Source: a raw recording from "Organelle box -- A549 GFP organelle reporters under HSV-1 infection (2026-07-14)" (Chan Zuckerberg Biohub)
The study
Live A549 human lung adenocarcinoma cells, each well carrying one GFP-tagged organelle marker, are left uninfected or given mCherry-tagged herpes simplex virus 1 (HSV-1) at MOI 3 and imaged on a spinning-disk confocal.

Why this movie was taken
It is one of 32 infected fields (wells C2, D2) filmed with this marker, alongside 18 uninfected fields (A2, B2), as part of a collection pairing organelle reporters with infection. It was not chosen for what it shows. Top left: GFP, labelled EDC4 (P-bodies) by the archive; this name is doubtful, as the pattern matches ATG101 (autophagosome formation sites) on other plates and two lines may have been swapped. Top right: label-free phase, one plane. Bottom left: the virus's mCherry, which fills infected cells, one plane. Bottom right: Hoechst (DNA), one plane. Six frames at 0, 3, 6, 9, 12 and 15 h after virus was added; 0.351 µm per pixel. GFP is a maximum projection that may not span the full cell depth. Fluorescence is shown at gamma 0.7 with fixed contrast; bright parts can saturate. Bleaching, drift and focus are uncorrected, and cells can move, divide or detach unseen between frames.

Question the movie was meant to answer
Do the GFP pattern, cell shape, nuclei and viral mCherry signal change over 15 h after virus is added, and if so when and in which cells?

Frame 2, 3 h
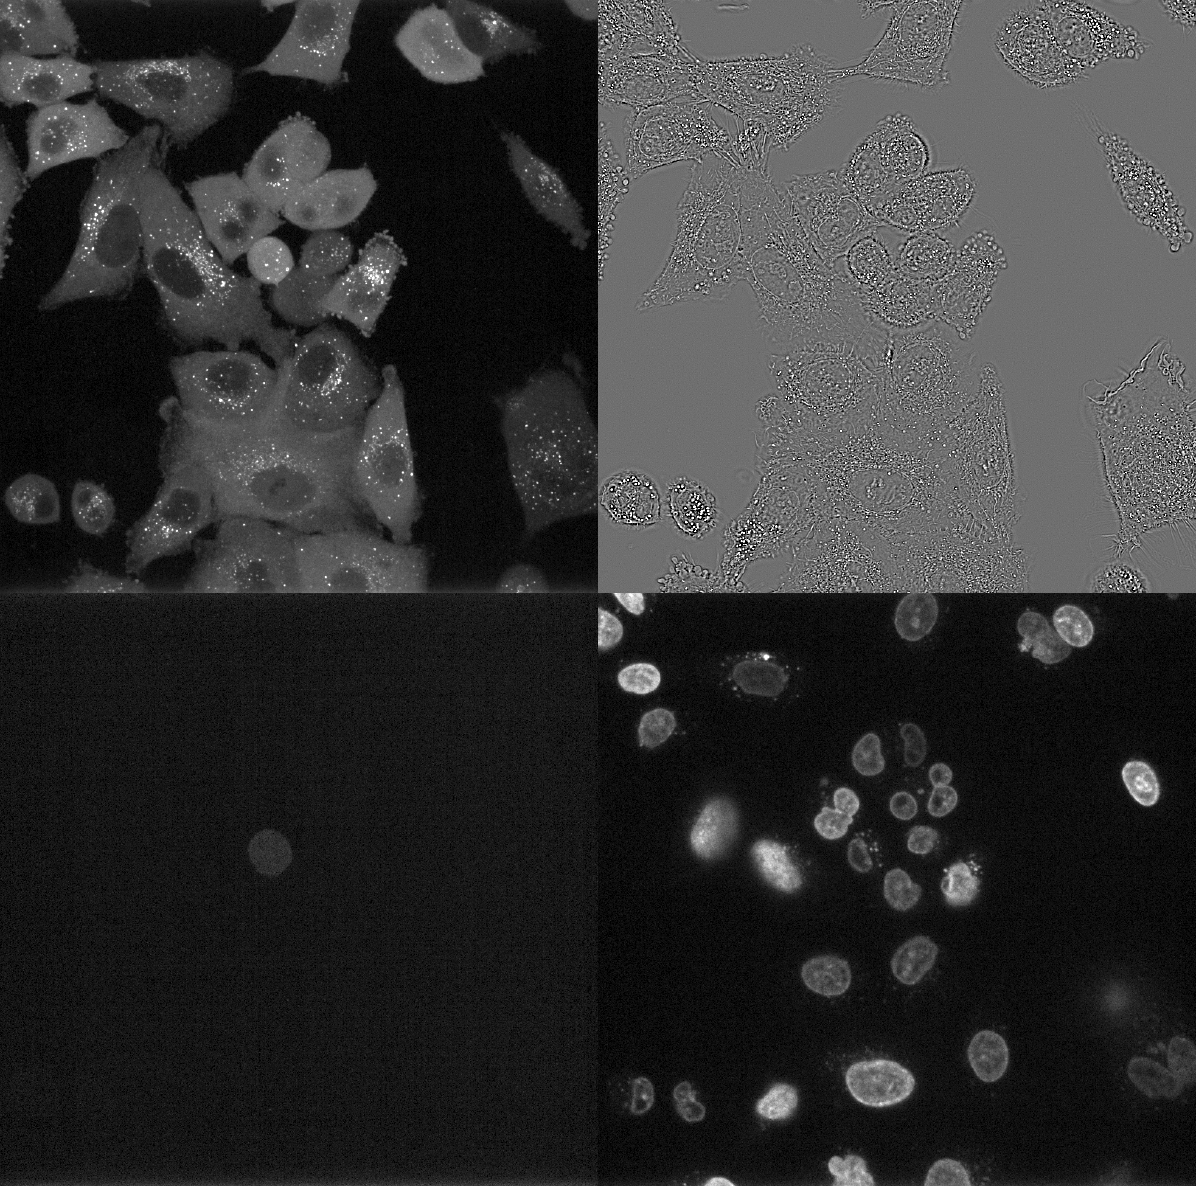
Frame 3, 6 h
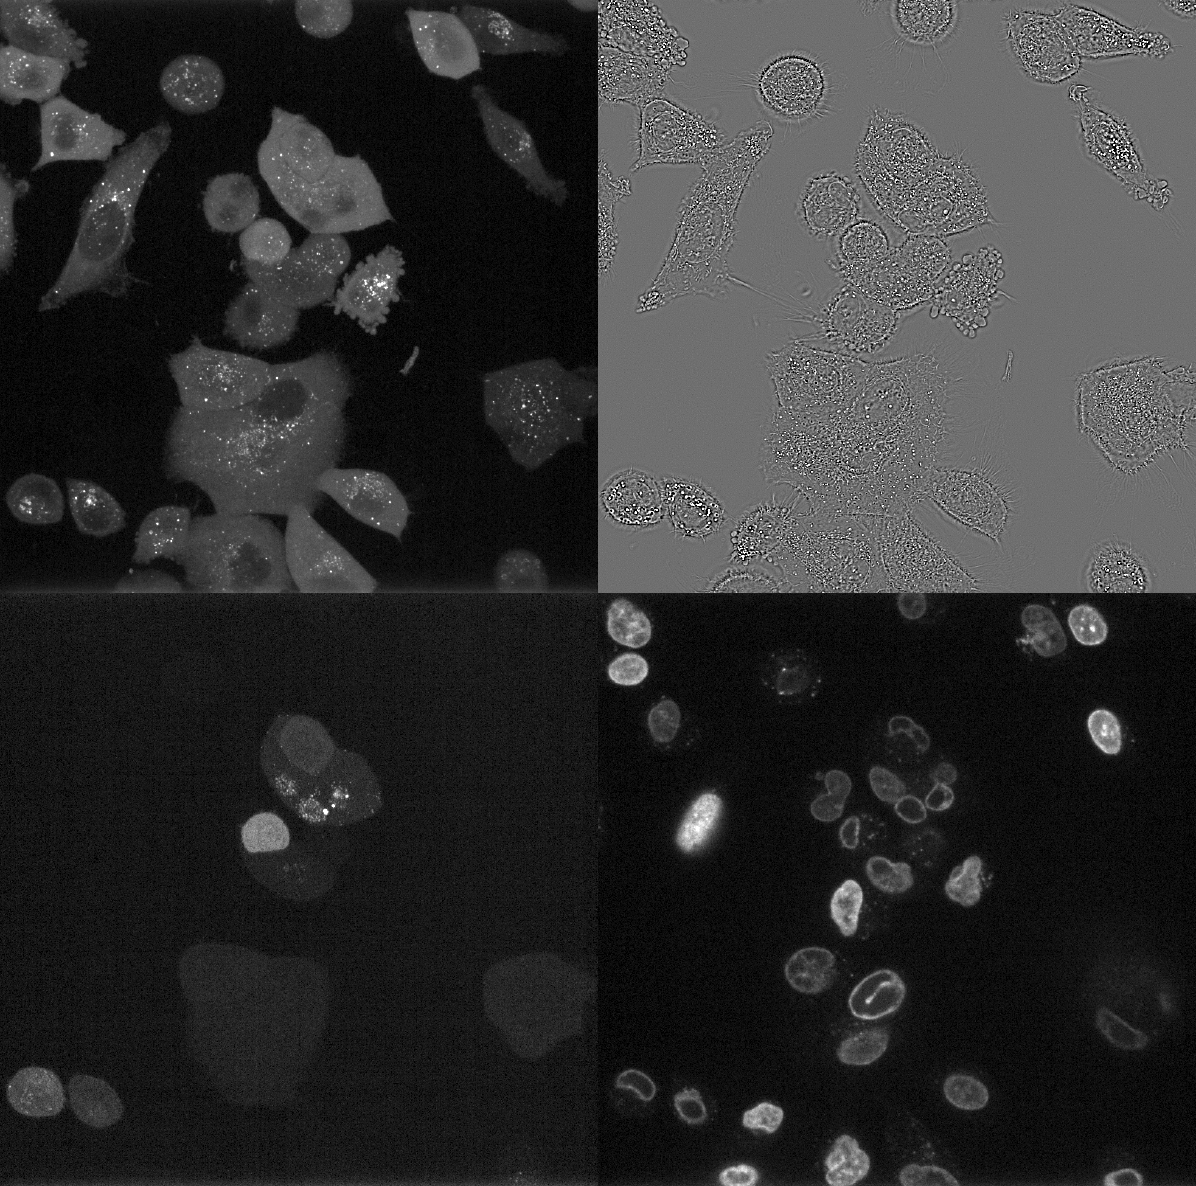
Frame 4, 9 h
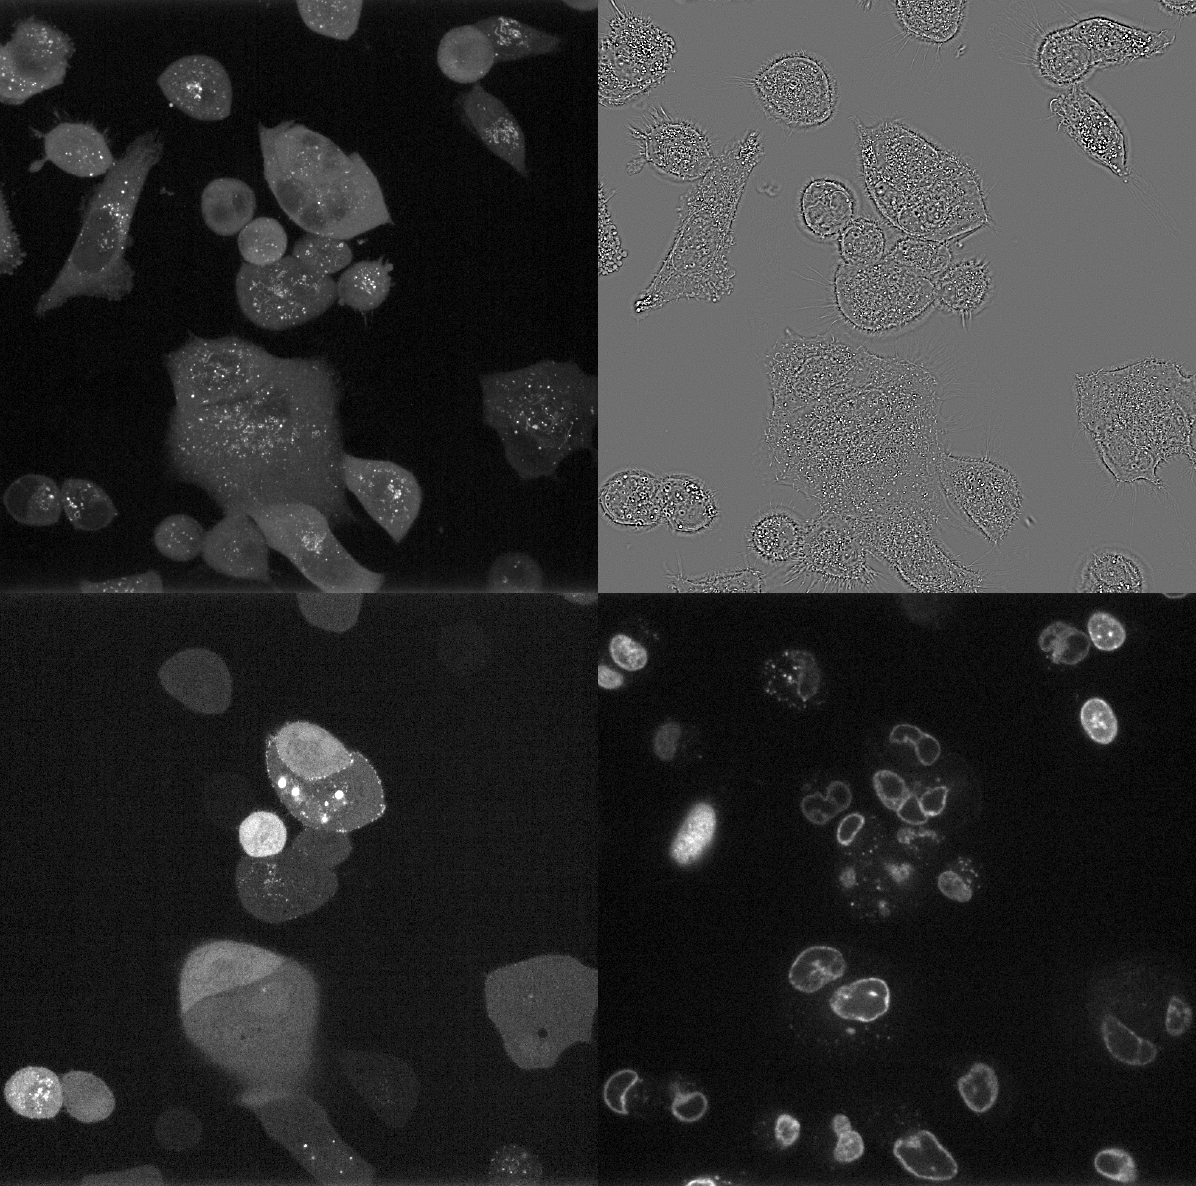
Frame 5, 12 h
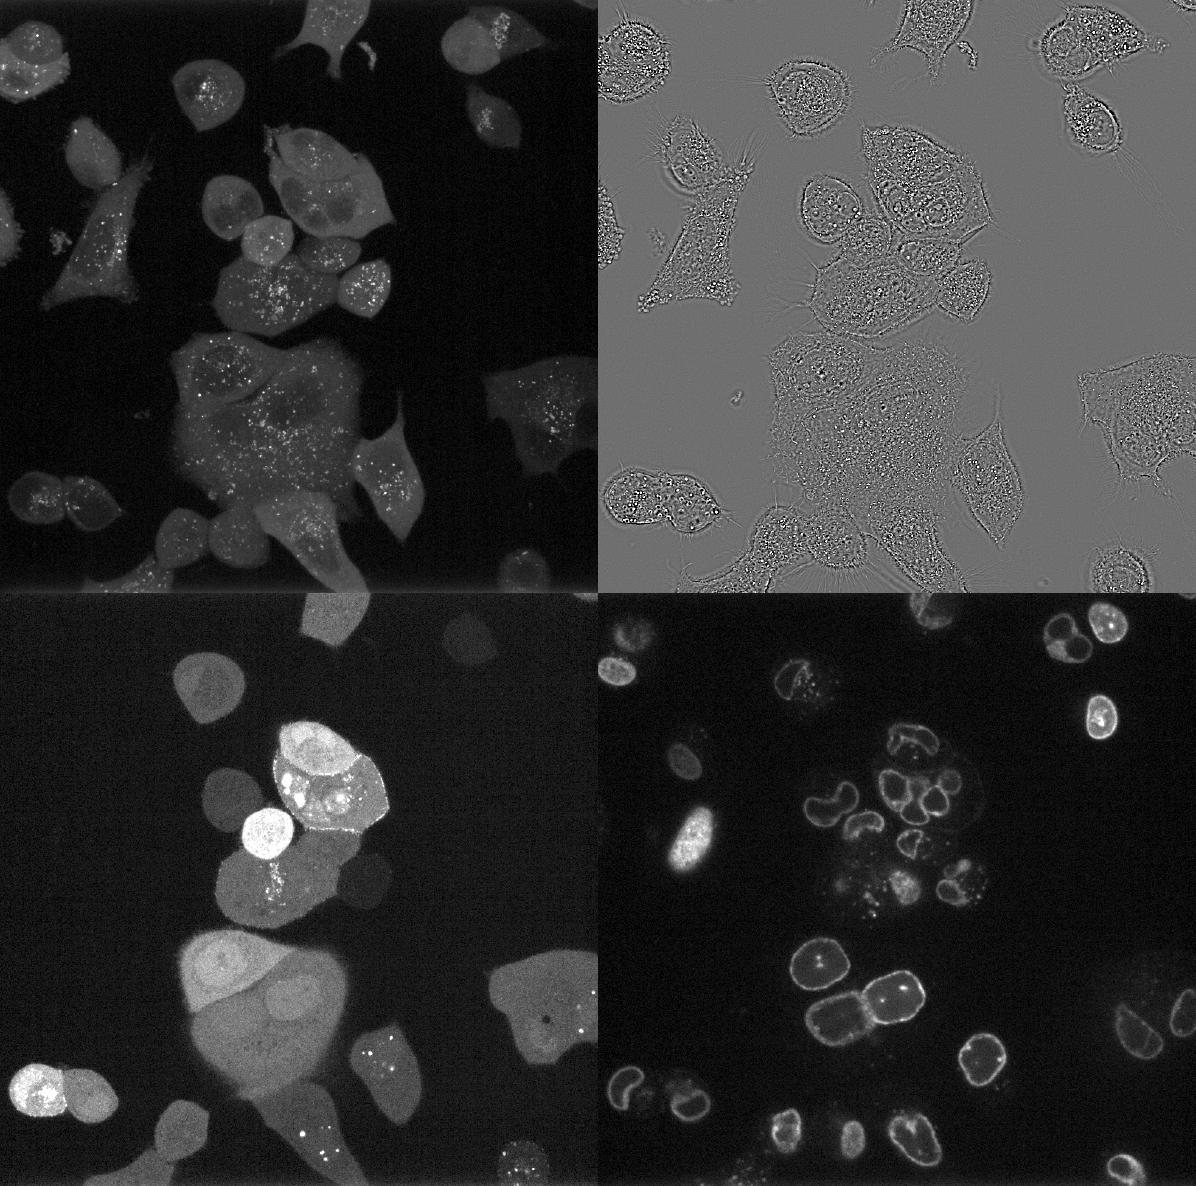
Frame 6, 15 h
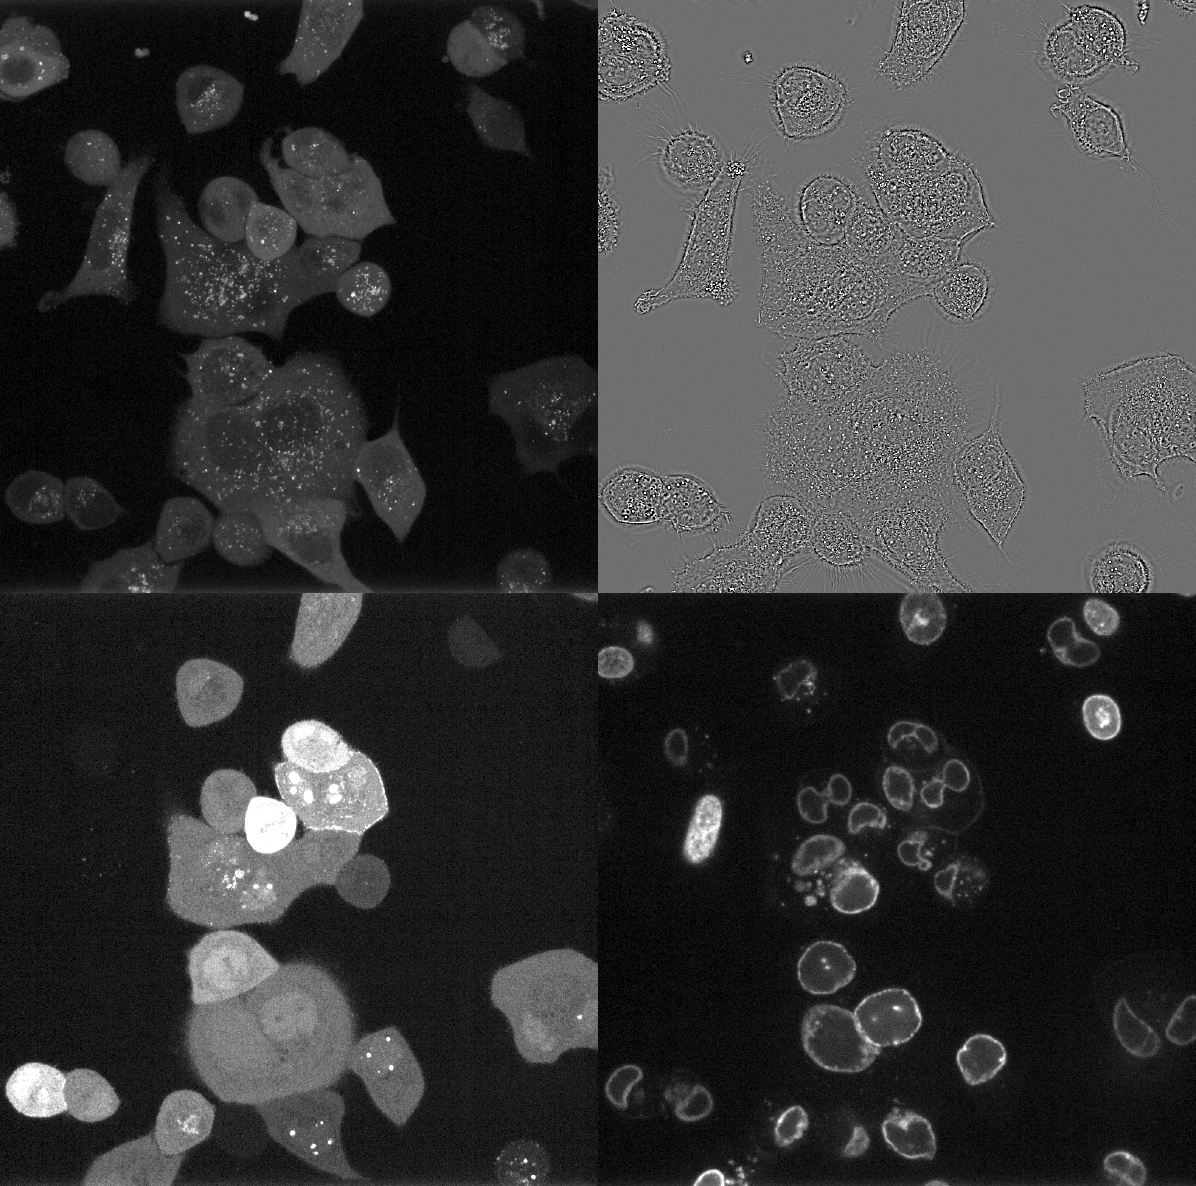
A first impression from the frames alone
Probable cell fusion, followed by wide re-spreading of the binucleate infected cell. Seen: the two bodies share one outline and even mCherry from 9 h, with spots between the nuclei. By 15 h the unit has spread leftward into the cleared gap as one cell. The small cell at its right comes to similar brightness but keeps a visible border. Inference: fusion between an expressing and a non-expressing cell would transfer viral products without new entry, and the later spreading shows that adhesion and motility survive hollowing of the nucleus. Re-spreading after rounding has several possible causes, including viral kinase effects on the cytoskeleton.

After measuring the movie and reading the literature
Herpes-infected cell fuses with neighbour, then spreads
Between 6 and 9 hours after herpes virus was added, one cell making viral red protein and one neighbour making none became a single body with even red signal and two nuclei, probably by virus-driven fusion, and that one body later flattened out again.

Limits first. The decisive tests, a membrane dye or mCherry z-stack, finer time steps and a fusion-defective virus, cannot be run on these data.

What happens. At 3 h two cells lie near the centre, each with one nucleus and its own outline: A, rounded, and B, large and spread. At 6 h they touch; A makes viral mCherry (14.9), B is at background (about 7), and the signal steps down at the contact. By 9 h they share one outline in GFP, phase and mCherry, at 28-31 throughout. The halves match at 9, 12 and 15 h, ratio 1.00-1.01, and two nuclei are clear at 15 h. The observation is confirmed for this one event.

Could B have switched on alone? Of 10 unfused cells near background at 6 h, 2 reached about 26 by 9 h, so it is possible; but both were already slightly brighter than B, and 0 of 8 cells as dark as B passed 13.7. With three matched time points and the loss of border in three channels, fusion remains far likelier.

Does it repeat? Clear mergers occur in 2 of 3 other infected movies, one from another well, and in 0 of 2 uninfected movies by eye. That control is weak: borders are faint and there is no mCherry. C2_9 had only an ambiguous contact. Infection as the cause is therefore inferred.

Where the reader went too far. Transfer of viral products without new entry is not shown: at MOI 3 B may have been infected already, and total mCherry rose five-fold, hiding any dilution. The spreading is real, 771 to 1954 µm² from 9 to 15 h, when 0 of 10 other tracked cells grew more than 1.25-fold. But A and B covered roughly 1,990 µm² at 3 h, and the fused body in C2_5 stayed at 1160-1273 µm². Spreading is thus one case, and not shown to follow from fusion. Adhesion survives in it; motility and viral kinases are untested.

Could the imaging create it? GFP projection may hide a border, but single-plane mCherry and phase agree, and nothing is averaged over time.

Known or new. HSV-1 fusion of neighbours is long known, genotype-dependent and called rare in ordinary infection (PMC5962101); some strains fuse a little (PMC10675736). The record names no strain and has no paper. What is left is a live example in A549, plus one unexplained spreading body.

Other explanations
1. B switched on mCherry by itself and lies tightly against A. About 0.09. For: 2 of 10 near-background cells rose to about 26 by 9 h without fusing; two touching lower cells were equal at 6 h yet distinct at 9 h. Against: 0 of 8 cells as dark as B did so; B would have to match A at three times while A rises; GFP and phase borders also vanish.
2. B left or slid over/under A. About 0.03. For: 3 h gaps and nuclei out of the Hoechst plane at 9 h. Against: two nuclei at 15 h, no detached body.
3. Binucleate before infection or failed division. About 0.01. A and B each had one nucleus in its own outline at 3 h.
4. Real fusion but spontaneous. About 0.07 (inside the 0.87). Two control movies by eye cannot exclude it.
5. Display, projection or excerpting. Below 0.02. The GFP maximum projection can hide a border between overlapping cells, and can raise apparent area or mass; the one-plane mCherry and phase show the merger independently. Frames are single time points, not averages. Quantisation can hide small steps but not the 6 h one. Bleed-through is unlikely given the weak spot correlation.
For spreading: recovery from early rounding (favoured); flattening; viral kinase action on the cytoskeleton (untested).

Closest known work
Nearest opened: PMC5962101 (passages). HSV-1 makes neighbouring cells fuse when any of four viral genes is mutated, or for wild type with salubrinal; fusion is called rare in ordinary infection. Same: HSV-1 syncytia, at 12 h. Differs: fixed, ZO-1-stained Vero cells, no live donor/recipient tracking.
PMC10675736 (passages): strain HB94 strongly fuses cells, HN19 only a small portion. Same: low-level fusion in some strains. Differs: fixed Vero at 24 h, MOI 0.01; A549 is listed among its lines.
PMC13556964 (review, passages): infected cells fuse directly with adjacent uninfected tumour cells through gB and gK/UL20 changes. Same proposed mechanism; no matching time-lapse found in the passages read.
Not opened, abstracts only: PMC12499918 and PMC10892784 (syncytial evolution, hyperfusogenic gB), PMC13431605 (US3 and F-actin, a lead for spreading only).
Left as new: live capture of one mCherry-positive/negative pair merging in A549, and the later spreading of that one body, which the searches did not find in print.

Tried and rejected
Dilution of donor mCherry as proof of transfer: masked by a five-fold rise in total signal. GFP mass conservation: A+B 196 at 6 h vs 204 at 9 h fits a merger, but the A/B split is wrong at 6 h and mass climbs to 386 as the unit flattens, so no weight. Even mCherry in one frame alone: rejected, two lower cells were equal at 6 h and distinct at 9 h. Lower pair as a second fusion in this field: likely by eye, but the half-to-half ratio was 1.18-1.20 and the mask took in a neighbour, so not counted. Automatic area masks in a check leaked into neighbours for the main unit and for later D2_6 frames (half ratios 0.96-1.25 there) and are not used; the main unit's evenness rests on a check and its area on a check. A': undecided. Nuclei at 15 h merged in automatic segmentation, so counted by eye. PMC11496782 had nothing relevant.

